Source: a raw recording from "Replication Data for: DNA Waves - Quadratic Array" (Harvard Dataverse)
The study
The authors push solutions of purified, fluorescently stained DNA by pressure through a microfluidic channel holding a square array of fixed micropillars (about 18 µm pitch) and film them by widefield fluorescence. There are no cells or enzymes, and single molecules are not resolved.

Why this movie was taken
It is one of many recordings in which DNA length (1 to about 166 kbp), concentration, buffer and pressure vary. Here: 20 kbp DNA, 422 ng/µL, 5x TE buffer with beta-mercaptoethanol (inferred 3%), nominally 1000 mbar; when the pressure was switched on or off is unknown. Single grey panel, 10x, field mid-array (inferred from file name). Grey is DNA-bound dye (YOYO-1); brightness roughly follows local DNA amount and illumination. Pillars and walls are dark. About 1.60 µm/pixel (inferred). 225 consecutive raw frames, 21.0 ms apart (exposure 19 ms), 22.21 to 26.92 s into a 49 s recording; no averaging. Contrast is fixed within this movie (gamma 0.8) and not comparable with others. Flow direction is not recorded, and fluid can pass several pillars between frames. The recording was not chosen for what it shows and may be uneventful.

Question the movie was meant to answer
How is the DNA distributed among the pillars under this condition, and does that distribution change over time?

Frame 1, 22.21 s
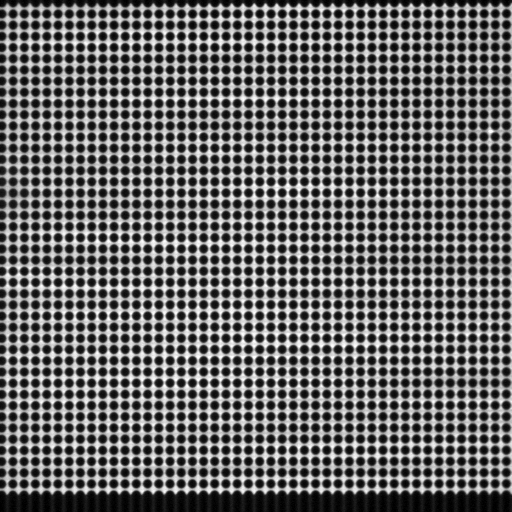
The system is a semidilute solution of 20 kbp DNA driven by pressure through a square lattice of fixed pillars. Each molecule is a random coil, roughly half a micrometre in radius with a contour of about 7 µm, well short of the 18 µm pillar spacing. At 422 ng/µL the coils overlap: scaling the overlap reported for 48.5 kbp DNA in this buffer (PMC10893274) gives about two-fold, and a simple packing estimate several-fold. The salt in 5x TE screens the charged backbones, leaving the coils more flexible and compact than in dilute buffer. Flow through the gaps shears and stretches the coils, and entropy pulls them back. When stretching outpaces relaxation, elastic stress can build up. In other work, long, concentrated DNA in square pillar arrays organises into regular concentration waves (PMC10893274). This recording asks whether shorter DNA at this concentration does so, or stays evenly spread.

Now DNA fills essentially every gap between the side walls, with no ordered wave pattern. It is not perfectly even: faint richer and poorer streaks run along the pillar rows for several posts, parallel to the walls, which suggests, without proving, transport along that axis. One patch of gaps at the left edge is dimmer, either a local DNA deficit or something blurring the signal, since the pillars there also lose contrast. One frame cannot show whether the solution is flowing.

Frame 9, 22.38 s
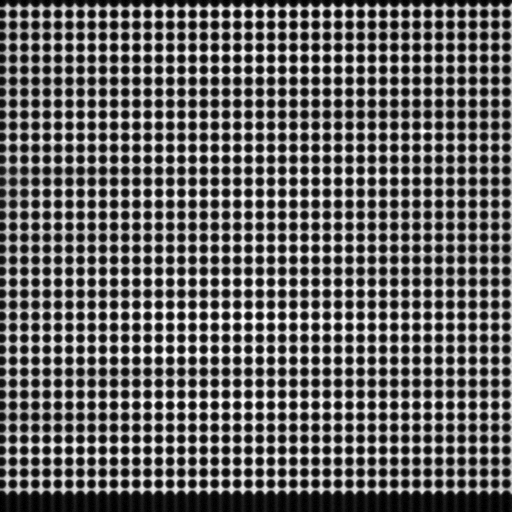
The solution is flowing fast along the pillar rows, which settles the axis that the earlier streaks only hinted at. The richer and poorer DNA streaks shift leftward by nearly seven pillar spacings every 21 ms, about 6 mm/s, so the DNA in view is replaced in roughly 0.14 s and a coil meets a new post about every 3 ms. One compact bright speck, probably a DNA clump or dye-binding debris rather than a single molecule, also travels left but far more slowly: nearly six pillar spacings in 0.17 s, or about 0.6 mm/s. It never leaves its lane. It probably rides close to the floor, the ceiling or another surface, where drag is greater, so it is a poor guide to the bulk flow.

The streaks have been exchanged over this interval, and a patch poorer over several neighbouring lanes has reached the lower left, while the even overall filling persists. Coils this size would probably need minutes to diffuse one spacing, so flow must be carrying the streaks. In gaps of a few micrometres this speed implies shear of a few thousand per second, probably enough to stretch crowded coils strongly, although stretching itself is not visible. DNA is not gathering into ordered waves; whether the streaks reflect elastic fluctuations or inherited unevenness remains open.

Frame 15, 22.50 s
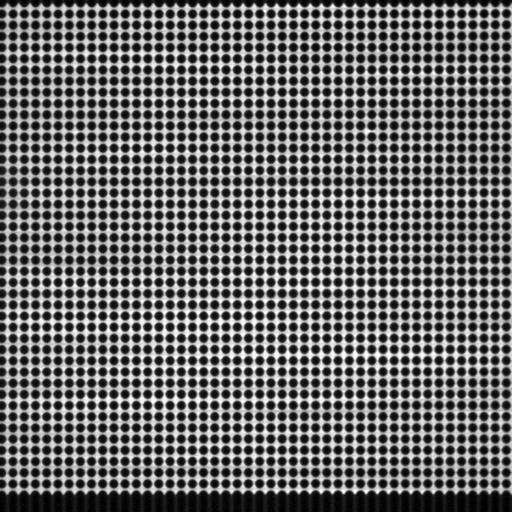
The solution keeps flowing left along the pillar rows, and a second slow tracer joins the first. Two bright specks in the same lane, about 26 pillars apart, each advance roughly five pillar spacings in 0.13 s, near 0.7 mm/s, with their separation essentially unchanged. The DNA streaks around them cross most of the field in the same time, at nearly 6 mm/s, so both specks lag the main stream about eight-fold. Two particles creeping at one steady rate suggest a layer of slow flow near a surface rather than random sticking; however, sharing a lane, they say little about other lanes.

The DNA stays spread through all the gaps while its faint unevenness turns over. Dim gaps lower on the left have filled in as the poorer patch there passes out of view, and faint depleted streaks now lie in other rows. The patch at the left edge has brightened part of the way, but its pillars stay low in contrast. That fits a fixed blur whose brightness rises and falls as richer and poorer DNA passes through it. Inherited unevenness and weak elastic fluctuations remain indistinguishable as the source of the streaks. No ordered wave has formed.

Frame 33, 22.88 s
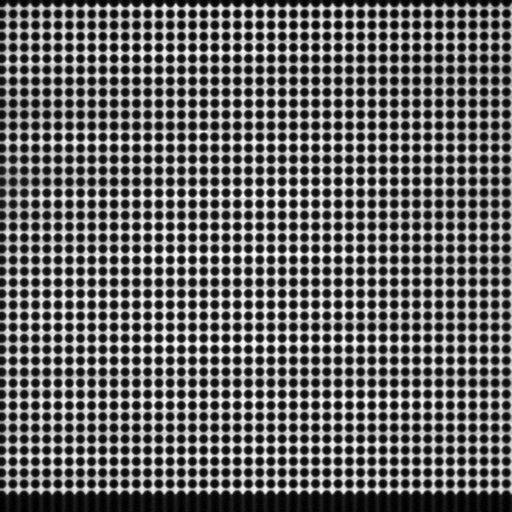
The solution keeps flowing steadily along the pillar rows at nearly 6 mm/s, carrying the DNA's unevenness without ordering it. The trailing tracer holds its lane and moves about 15 pillar spacings left in 0.38 s, again near 0.7 mm/s, while its leading partner has left the field at the left edge. In the same 0.38 s the main stream refills the view two to three times. A molecule therefore passes a post every 3 ms or so. The relaxation time measured for 48.5 kbp DNA at similar concentration is 1.43 s (PMC10893274); scaled to 20 kbp this suggests one to a few tenths of a second, so coils probably cannot recoil between posts. Elastic stress should therefore build up, but it is not visible here.

Faint depleted streaks near the left side fade and reappear within roughly 0.1 s, as expected when flow sweeps them past. The left-edge patch is dim again, with its pillars still blurred, which favours a persistent optical effect with passing deficits on top. DNA still fills every gap, with no ordered wave.

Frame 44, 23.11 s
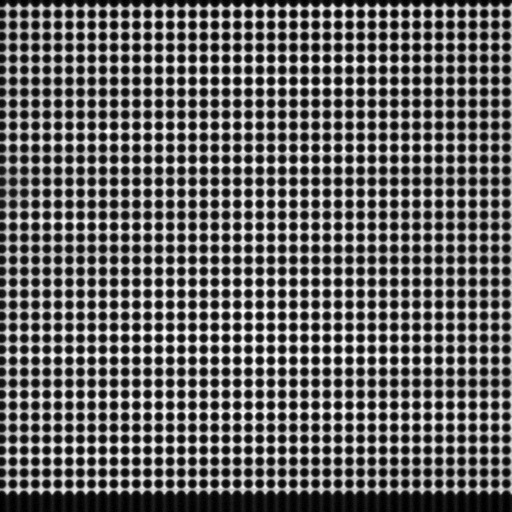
The solution keeps flowing at an essentially constant rate, and DNA stays spread through every gap. The streaks still move left by nearly seven posts per 21 ms, with no pause, while the bright tracer keeps to its lane and creeps about 8.6 pillar spacings farther left in 0.23 s, again near 0.7 mm/s. A strong elastic instability would probably make the stream speed up, slow down or cross between lanes as a whole; the bulk speed shows no such swing, although the tracer samples only one slow layer.

The DNA still varies weakly between lanes. A richer streak, absent at the start, now lies along roughly nine posts in a lane on the left, while poorer streaks nearby have faded or shifted. Such long, thin streaks would fit parcels of uneven concentration being drawn out between posts, with little mixing across lanes, though each exposure also smears moving DNA over about six posts.

The patch at the left edge remains dim here for much longer than flow needs to cross it, so a drifting deficit cannot be the whole explanation; a fixed blur probably dominates.

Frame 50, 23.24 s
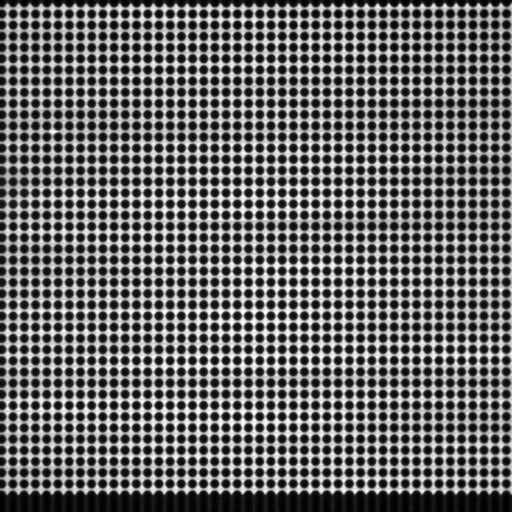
The main DNA stream runs about eight times faster than the bright tracer. The tracer still moves steadily left, 4.8 pillar spacings in 0.13 s, or about 0.7 mm/s. In a lower lane, however, a sharply DNA-poor streak enters from the right and travels left, its leading end passing mid-field within about 0.06 s, close to 6 mm/s. The richer streak on the left has also gone, far faster than the tracer's speed would clear it. The tracer probably rides near the floor, the ceiling or another surface, where flow is slower.

At this speed coils pass a post about every 3 ms, leaving little time to recoil. That should favour elastic stress, yet DNA fills every gap and the streaks stay thin and weak, with no ordered wave. The poor streak keeps its length and its lane as it travels, so it is carried along rather than spreading sideways. The left-edge patch remains slightly dim.

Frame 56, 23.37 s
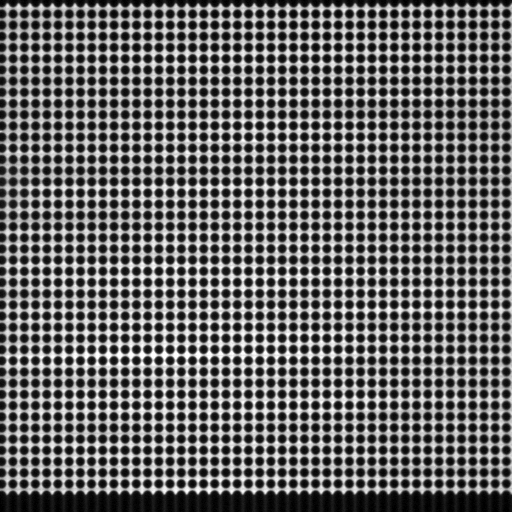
The main DNA stream is carrying its unevenness leftward much faster than the tracer moves. The DNA-poor streak that had reached mid-field slides along its own lane into the left part of the field, fading as it nears the edge, and is gone by the end, about 0.13 s later. That fits the bulk speed of nearly 6 mm/s. The bright tracer covers only about 4.7 pillar spacings to reach the left edge, still near 0.7 mm/s. Such steady slowness probably reflects a position near the floor or ceiling, where drag is greater, rather than intermittent sticking.

Fresh, short DNA-rich streaks now lie in other lanes, including one right of centre, so turnover continues without visible growth. Any elastic stress from the crowded coils has not gathered them into ordered waves. The left-edge patch stays slightly dim while streaks pass through the field, which favours a persistent cause such as blur or uneven illumination.

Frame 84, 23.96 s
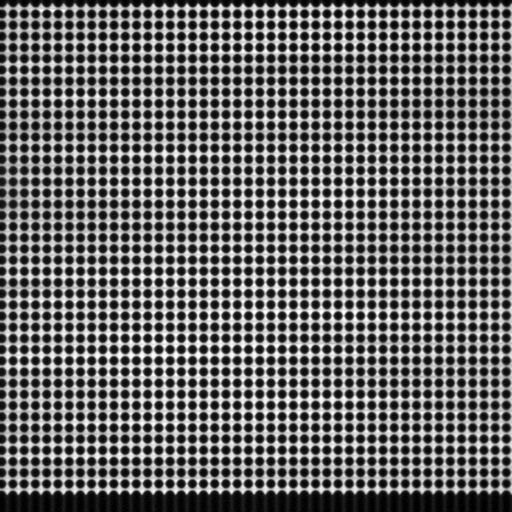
The DNA's unevenness is being continually renewed rather than building up. At nearly 6 mm/s, flow replaces the solution in view about four times in this 0.6 s, yet the newly arrived DNA is as weakly streaked as before, varying by only 3 to 4% about the mean. A rich streak near mid-field is gone within 0.1 s; a poorer one then shows in a nearby lane, and another rich streak appears lower down and is lost just as quickly. Poorer streaks now lie toward the left, in lanes that were more even. Either upstream solution keeps delivering this unevenness, or crowded, stretched coils keep making small elastic fluctuations that decay or leave before growing.

One caution on reading streaks as drawn-out parcels: during one exposure DNA moves roughly six posts, so short streaks may be mostly motion smear, though the longest exceed that. The left-edge patch persists through this turnover, favouring a fixed optical cause. No ordered wave has formed.

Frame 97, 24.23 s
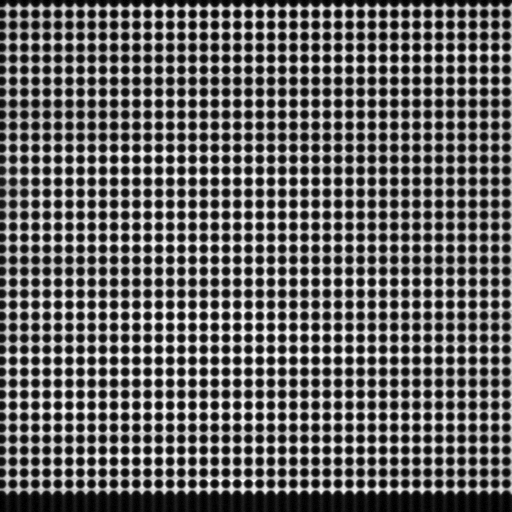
The flow keeps replacing weakly uneven DNA without making it more uneven. The poorer streaks that lay toward the left at the start, some spanning a few neighbouring lanes, have mostly cleared within about 0.14 s, leaving that region more even. By the end, a new faint deficit lies in lanes above the old ones, with a short richer streak near the upper right.

The short bright streak beside the lower wall is different: it is a compact clump carried in the main stream and smeared by the exposure. It covers about nine, then seven, posts between successive frames, roughly 6 to 8 mm/s. This shows material itself moving at about the speed of the concentration pattern, so the pattern is largely being carried rather than travelling through the fluid as a wave. The changing steps suggest that local speed varies along a lane, or that the clump changes height.

Neighbouring lanes being poor together hints that some unevenness is broader than a single drawn-out thread. No deficit deepens, repeats at a regular spacing or forms a front, so there is still no ordered wave. The small left-edge patch stays dim, its pillars low in contrast, which strengthens the case for a fixed optical cause.

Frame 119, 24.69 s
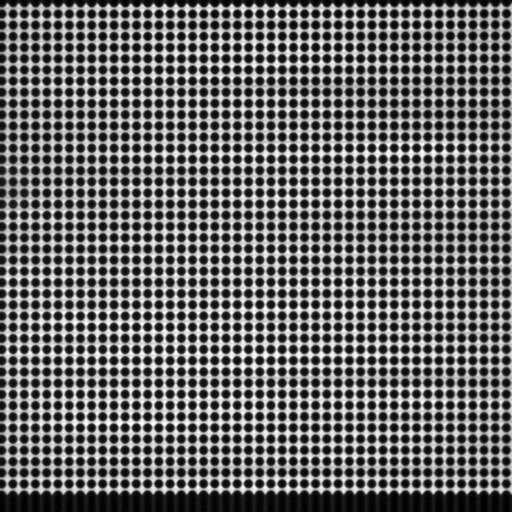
The DNA solution remains in the same weakly uneven flowing state, even though this 0.46 s is long enough at the bulk speed for about three refills of the view. The DNA-poor streaks that lay across the upper left lanes are gone or moved within about 0.1 s. Midway, a rich streak briefly lies almost beside a poor one near the left edge, and both are lost by the next view. By the end, poorer lanes lie in the upper right while thin richer streaks lie among and below them.

Rich and poor lanes lying so close together means DNA is barely mixing sideways, as expected when coils cross the field far faster than they can diffuse one post spacing. The streaks are in fact narrower than a lane: the two sides of one lane vary almost independently, and next-door lanes are only weakly alike. Averaged over the recording, streaks are only a few per cent stronger at the downstream side than where they enter. Most of the unevenness therefore already exists when the solution reaches this field, whether formed earlier in the array or inherited. The left-edge patch is still dim, but its depth varies, so passing DNA deficits probably add to a fixed optical effect.

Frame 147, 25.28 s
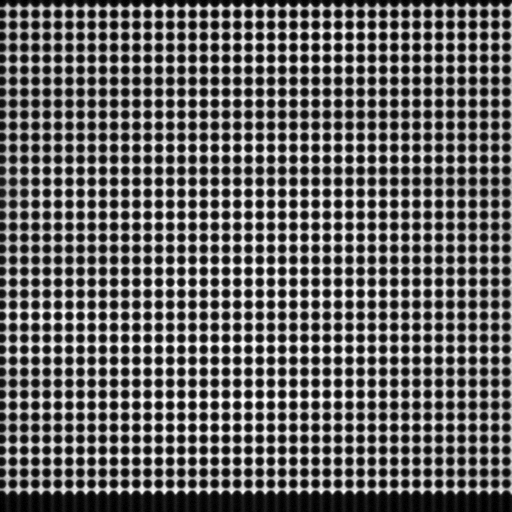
The DNA solution remains weakly uneven and flowing, and another 0.6 s, about four refills of the view, brings no lasting change. A DNA-poor streak spanning about ten posts in one left-hand lane is gone within 0.1 s, and a short rich streak then appears and vanishes a few lanes above it. By the end, the thin streaks have given way to a faint, broader deficit over several neighbouring upper-left lanes, which again suggests that some unevenness is wider than one lane.

At nearly 6 mm/s, shear in the gaps should reach a few thousand per second. With relaxation probably one to a few tenths of a second, coils should be strongly stretched, so elastic fluctuations are plausible. Yet no deficit sharpens into a front or repeats regularly. In the same kind of array, waves are reported to be absent when the DNA contour is shorter than the distance between pillar rows (PMC10893274). A 7 µm chain cannot bridge the 18 µm between posts, so disturbances at one post may fail to couple to the next. The left-edge patch varies in depth but persists, as before.

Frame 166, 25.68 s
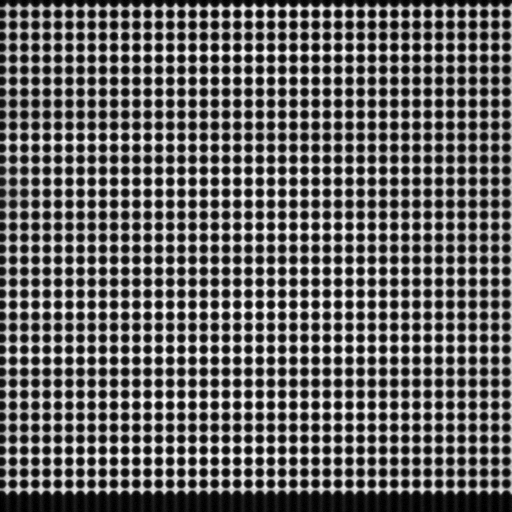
The DNA solution stays in the same weakly uneven flowing state, with each deficit swept away or relaxing before it can deepen. A DNA-rich streak that lay beside the left edge in a mid-lower lane is gone, and the broad upper-left deficit has broken up. A poor streak then darkens one left-hand lane and largely clears within about 0.06 s, as expected if flow carries it out at nearly 6 mm/s. By the end, thin rich streaks lie in an upper lane near mid-field and in a left-hand lane, while DNA is slightly poorer over several lanes toward the right.

A compact bright speck now sits between posts in the upper left. It has appeared within the last 0.06 s and has stayed in exactly the same place for three successive frames, while the main stream around it moves nearly seven posts per frame. It is therefore probably a clump arrested on a post or surface, not one creeping along like the earlier tracer. DNA still fills every gap without ordered waves, and the left-edge patch remains dim.

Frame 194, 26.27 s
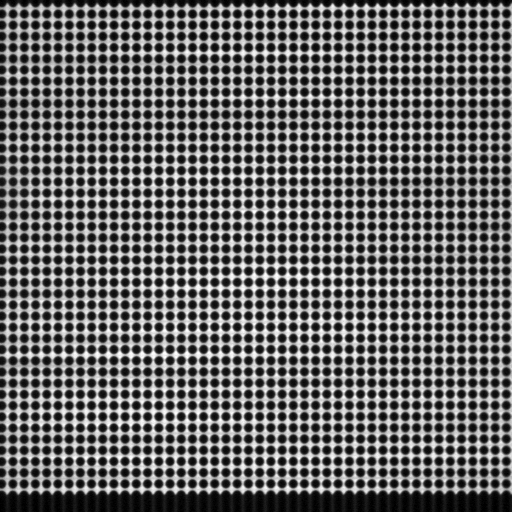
The DNA solution stays weakly uneven and flowing, and another 0.6 s, about four refills of the view, again leaves no lasting pattern. A DNA-poor streak in the lower left has largely gone within 0.1 s. Other deficits come and go in nearby lanes, and by the end poorer streaks lie in lanes left of centre and toward the right edge, with a thin richer streak low on the left. Depletion at the upstream side as well as downstream shows that much of the unevenness arrives with the flow, although it could have formed either before the array or among its earlier posts.

The compact speck in the upper left is gone. It stayed in the same gap for one more frame, about 0.08 s in all, and then vanished within 21 ms without creeping to the next post. That fits brief arrest and release into the fast stream, or loss from focus, rather than slow travel near a surface. No deficit sharpens into a front, so the crowded coils still form no ordered wave.

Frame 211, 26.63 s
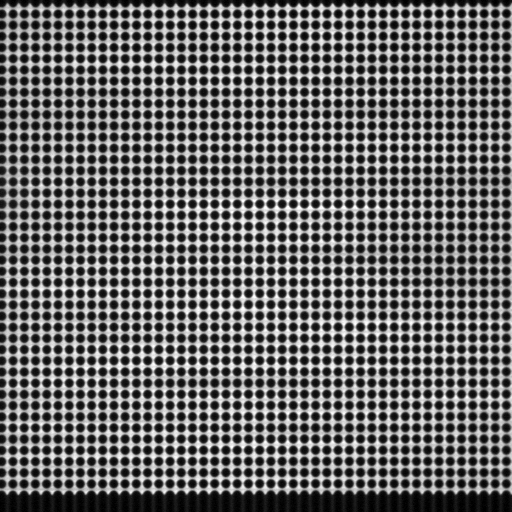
The DNA solution remains weakly uneven and flowing. In 0.36 s, two to three refills at the bulk speed, one set of thin streaks is exchanged for another. The thin rich streak low on the left is gone, and lower-left lanes change only faintly from view to view. By the end, a short poor streak lies in one lower lane left of centre, a rich streak lies right of centre, and DNA is poorer by about 6% over several neighbouring lanes toward the right edge, at about mid-height, among the deepest broad deficits so far. That side has been dim in several views, but the affected lanes and depth vary, so passing deficits add to any illumination falloff.

Upstream depletion does not argue against elastic fluctuations: this field is mid-array, so stretched coils could have produced them before entering view and already reached a steady, weak level. Companion recordings started from rest point that way, without proving it, since travelling streaks appear within about 0.2 s of the flow starting, probably too soon to come from the inlet. Either way, crowded 20 kbp DNA still fills every gap without an ordered wave.

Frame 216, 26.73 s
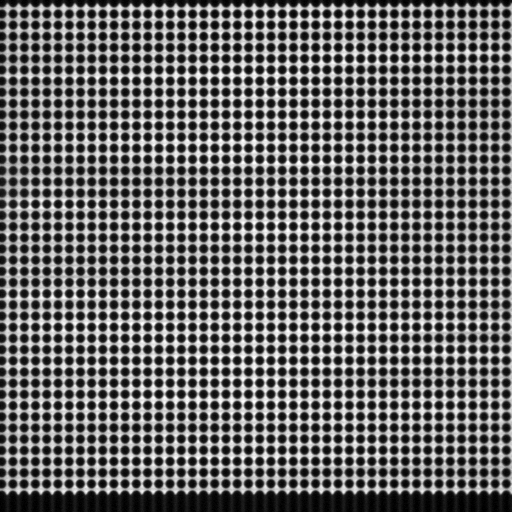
The DNA solution is still flowing left at nearly 6 mm/s, and the largest DNA-rich region yet is now crossing the field. It enters from the right above mid-height, about 8% richer than average over several neighbouring lanes, and reaches the centre about 0.1 s after the start, moving at 5 to 6 mm/s with the stream. The deficit toward the right edge at mid-height is likewise carried leftward and fades as it goes. A DNA-poor streak in a lane between them extends inward from the right, its leading end advancing six to seven posts in 21 ms. All three move at the bulk speed, so arrival from upstream explains these changes better than illumination falloff.

By the end, thin rich streaks lie within and below the richer region and in two lanes toward the left, while poorer lanes remain on the right. Rich and poor stretches also share a lane, so concentration varies along the flow as well as across it. A patch this broad shows that many lanes can rise together, yet it passes as one irregular parcel, not as one of a repeating series. Inherited unevenness or elastic fluctuations could both cause this; no front or ordered wave forms.

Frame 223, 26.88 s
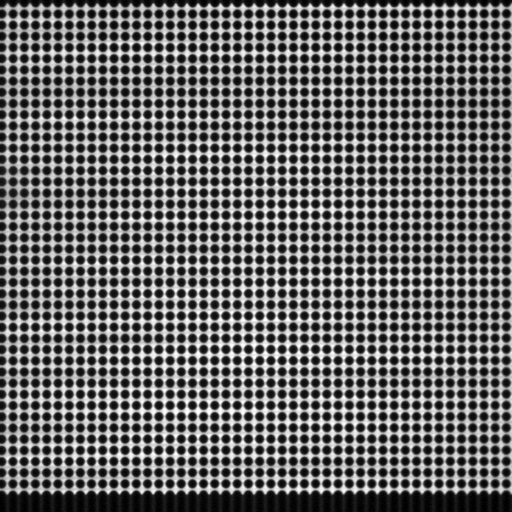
The DNA solution ends this stretch much as it began, flowing between the pillars with weak, short-lived unevenness. The broad DNA-rich region that lay at the centre is carried to the left edge within about 0.08 s and is gone, as are the thin rich streaks around it; 0.15 s is enough for flow to replace all the solution in view. A short DNA-poor streak now lies in a lower-left lane, and DNA remains slightly poorer over several upper lanes toward the right. The left-edge patch is darker again, consistent with passing deficits adding to a fixed optical effect.

Over nearly 5 s, then, individual streaks turn over in about a tenth of a second while the overall distribution stays nearly uniform. That steady balance means unevenness is supplied as fast as flow or relaxation removes it, whether inherited from upstream or generated by stretched, overlapping coils. Under this condition, 20 kbp DNA is probably too short to organise into waves: in such arrays they are reported to need a contour at least as long as the distance between pillar rows (PMC10893274), although this movie measures neither stress nor relaxation.

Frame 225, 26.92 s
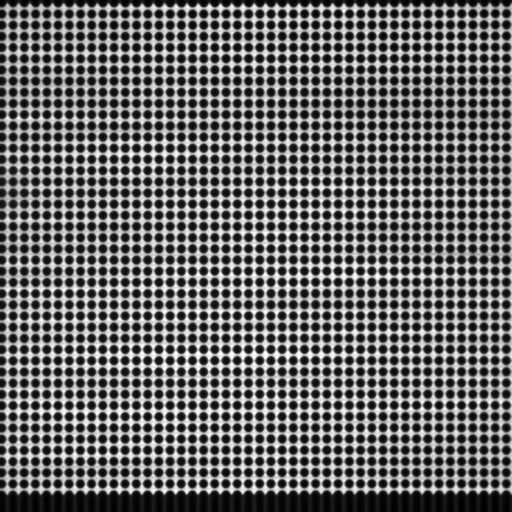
The DNA solution stays weakly uneven and flowing. In these 42 ms the main stream moves only about 14 posts, so roughly a third of the solution in view has been replaced and the rest shifted along. The short DNA-poor streak in the lower-left lane is gone from its place, as expected if it was carried out at the left edge, although relaxation could also erase it. Across the upper lanes toward the right, a broader shallow deficit of about 5% persists with changed detail, as partial replacement would allow. Thin richer streaks now lie in a lane near mid-field and in a lower lane on the right, no stronger than earlier ones.

The left-edge patch looks slightly less dark but remains, again fitting a fixed optical effect plus passing deficits. The 20 kbp DNA therefore leaves this stretch still filling every gap without ordered waves. Upstream unevenness and weak elastic fluctuations of crowded, stretched coils both remain possible sources of the streaks, and this field alone cannot separate them.

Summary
Crowded 20 kbp DNA coils flow under pressure past a square array of posts. At 422 ng/µL, coils overlap, about two-fold or more. Shear stretches them and entropy recoils them, so elastic stress can build up if posts arrive faster than coils relax. Here a coil meets a post about every 3 ms, while relaxation probably takes one to a few tenths of a second.

From 22.21 to 26.92 s, DNA filled essentially every gap and formed no ordered waves. The DNA streaks moved left at a steady 5.8 mm/s in all lanes throughout, replacing the view about every 0.14 s. A smeared clump near the lower wall moved at a similar 6 to 8 mm/s (24.19–24.23 s), so the pattern is largely carried by the fluid. A bright tracer, probably a clump, crept left in one lane at only 0.7 mm/s, from the right side at 22.21 s to the left edge by 23.37 s. Another clump sat still in one gap for about 0.08 s near 25.66 s.

Thin rich and poor streaks, narrower than a lane, and broader shallow patches over several lanes, turned over at any one place within about 0.1 s. The largest was a DNA-rich region, about 8% above average, that crossed from right to left between 26.65 and 26.8 s.

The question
DNA is spread almost evenly among the pillars, with streaks along the flow that vary by 3 to 4% and occasional excesses or deficits across neighbouring lanes. Its local distribution changes continually, but the overall pattern does not: 22.21, 23.11, 24.23, 26.27 and 26.92 s show different streaks on the same even background.

The movie answers clearly for this field and these 4.7 s, and partly for the condition. It cannot show start-up, other parts of the array or slower changes, and brightness only roughly follows DNA amount. A dim left-edge patch, also present in companion recordings, even at rest, is a fixed optical or device effect. Whether the streaks come from upstream or from elastic fluctuations is not settled.

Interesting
1. Ordered waves are absent although coils should be strongly stretched. In such arrays, waves are reported to be absent when the DNA contour is shorter than the distance between pillar rows (PMC10893274); here it is about 7 µm against 18 µm. The absence is sure, the cause is a guess. Repeating with 48.5 and 166 kbp DNA at matched concentration and speed would test it.

2. Weak unevenness was renewed without lasting growth, and was only about 4% stronger at the downstream side. A companion recording at 500 mbar, flowing at less than half the speed, has streaks of similar strength. In recordings started from rest, a frozen lane-to-lane pattern gives way to travelling streaks within about 0.2 s, probably too soon to come from the inlet. This favours fluctuations made within the array, but unevenness left there by earlier flow is not excluded. Filming from inlet to outlet while stepping the pressure, with a passive dye as control, would decide.

3. The tracer moved about eight times slower than the stream, yet steadily (22.21–23.37 s). It may have ridden near the floor or ceiling, where drag is greater. The speed difference is sure, the cause is a guess. Seeding beads and tracking them at several focal depths would test it.

